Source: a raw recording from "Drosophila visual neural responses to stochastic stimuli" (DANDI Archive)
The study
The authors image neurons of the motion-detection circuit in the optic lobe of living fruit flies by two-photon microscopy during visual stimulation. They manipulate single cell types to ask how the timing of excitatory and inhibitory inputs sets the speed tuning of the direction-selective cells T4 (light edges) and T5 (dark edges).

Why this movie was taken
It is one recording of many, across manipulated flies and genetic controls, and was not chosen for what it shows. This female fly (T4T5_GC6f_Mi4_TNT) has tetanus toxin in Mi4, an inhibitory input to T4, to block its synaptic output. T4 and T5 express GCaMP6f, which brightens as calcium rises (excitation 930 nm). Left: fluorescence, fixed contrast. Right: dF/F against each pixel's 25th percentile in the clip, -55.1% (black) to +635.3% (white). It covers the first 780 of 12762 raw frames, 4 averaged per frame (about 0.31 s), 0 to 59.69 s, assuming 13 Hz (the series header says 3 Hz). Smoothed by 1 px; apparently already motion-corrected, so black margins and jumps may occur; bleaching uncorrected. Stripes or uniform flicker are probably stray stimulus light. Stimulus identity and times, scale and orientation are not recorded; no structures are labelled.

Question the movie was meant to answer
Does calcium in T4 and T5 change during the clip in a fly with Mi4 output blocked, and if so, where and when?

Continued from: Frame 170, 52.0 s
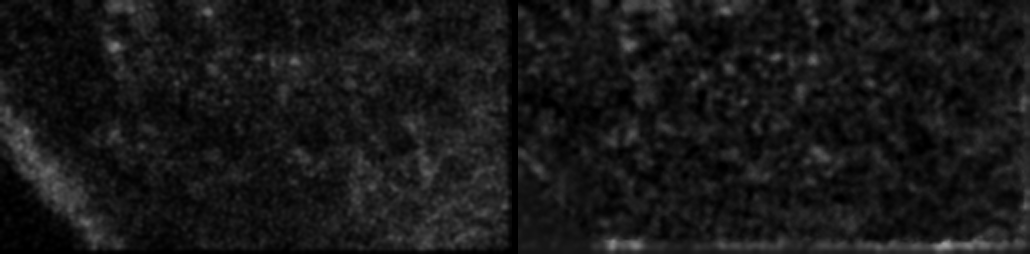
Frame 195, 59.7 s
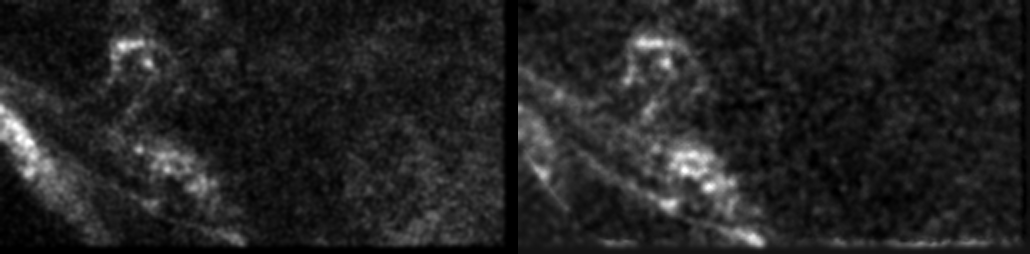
T4/T5 cells stay near baseline until about 57 s, then begin a sequence still strong when the clip ends. A curved arbor in the far neuropil brightens from 57.5 s, peaks near 58.2 to 58.5 s and fades. At 59.4 s processes near the band begin to light, and by 59.7 s a hooked arbor, a larger cluster of bright spots, perhaps varicosities, thin neurites and one end of the band are all active in both panels. The neuropil between the far and near sites stays almost silent, so this is not a wave crossing toward the band. It closely repeats 8.3 to 10.8 s: the same far patch, then the same near-band cluster and the same end of the band, and so probably the start of another wave away from it.

Strong or ordered activity near the band has recurred at about 11, 23, 36, 48 and 60 s, and the last pattern repeats the first after 48.9 s. Unmanipulated control flies of the dataset show similar 12 s spacing and 48 to 49 s repeats, so a four-part repeating stimulus is far likelier than spontaneous activity. The area outside the tissue is brightening again, as in the first and third waves.

So calcium does change, in brief local responses and travelling waves. Stray light suggests that light edges, and hence T4, drive the first and third waves and dark edges, hence T5, the second and fourth. Responses to light edges clearly survive Mi4 block, but a change in their size or timing cannot be judged from this clip.

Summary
T4 and T5 compare signals from neighbouring points in visual space, T4 for light edges and T5 for dark ones [PMC5582866], and report motion as calcium rises in retinotopically arranged arbors. From other work, Mi4 inhibits the base of the T4 dendrite together with C3 and CT1 [PMC6338461]; tetanus toxin should block its part here. After a brief shared rise at the start, the population rests until a far patch responds at 8.3–10.2 s. Four travelling waves follow, about 12 s apart. The first (10.5–13 s) starts beside the band and moves away from it; the second (22.5–25 s) does the same more weakly. The third (33.5–36.6 s) crosses from far neuropil toward the band, and so does the weaker fourth (46.8–48.9 s). At 57.5–59.7 s the opening of the first wave is repeated. The band joins the first and third strongly, and its activity runs along it in opposite directions in the two. Smaller local responses occur near 15.7, 19.1, 29.5 and 38 s. Most strongly active processes stay above half their peak for about 0.6 s. Moving edges recruiting successive columns probably explain the order, although focus shifts reshape some outlines.

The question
Yes, calcium clearly changes in T4/T5 processes, in brief local responses and travelling waves. At 12.3 s and 24.3 s active groups lie in neuropil away from the band; at 36.0 s and 48.6 s they lie near it, and raw fluorescence agrees with dF/F. At 0.0 s no coherent group is active. The steadiest evidence is the advance from 33.5 to 34.8 s, when the tissue hardly moves, and the front along the band at 10.8–11.7 and 34.8–36.0 s. GCaMP6f alone cannot separate T4 from T5. The dark area outside the tissue, however, brightens during the first and third waves, stays bright, and dims during the second and fourth. This is probably stray light from a screen crossed by light and then dark edges, so T4 probably drives the first and third waves. If so, T4 still responds strongly, briefly and in order with Mi4 blocked. Whether its tuning or response size has changed needs matched controls with known stimulus speeds.

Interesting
First, near-band activity recurs about every 12 s and the whole pattern repeats after 48.9 s. Unmanipulated control flies with an Mi4 or an Mi1 driver repeat after 48–49 s with the same cycle of background light. A four-part stimulus, light then dark edge in one direction and light then dark in the other, is likely; I am fairly confident. Recovered stimulus times would test it.

Second, waves in the same direction share arbors (the second lies 81% within the area of the first), whereas the opposed second and fourth waves share almost none (1%) and the opposed first and third overlap in part (41%). Different directional subtypes, which occupy different lobula plate layers, could explain this; confidence is moderate, because focus shifts and weak responses also reduce overlap. Subtype-specific drivers would test it.

Third, the band rises about 2.5- to 3-fold above rest in the first and third waves but less than onefold in the second and fourth, and thin neurites beside it brighten with nearby arbors (10.5–11.7, 36.0–36.6, 59.7 s). The band could be T4 dendrites in the medulla and the neurites their axons. Confidence is low, since no structure is labelled. Drivers for T4 or T5 alone, with a calcium-insensitive red marker, would settle it.

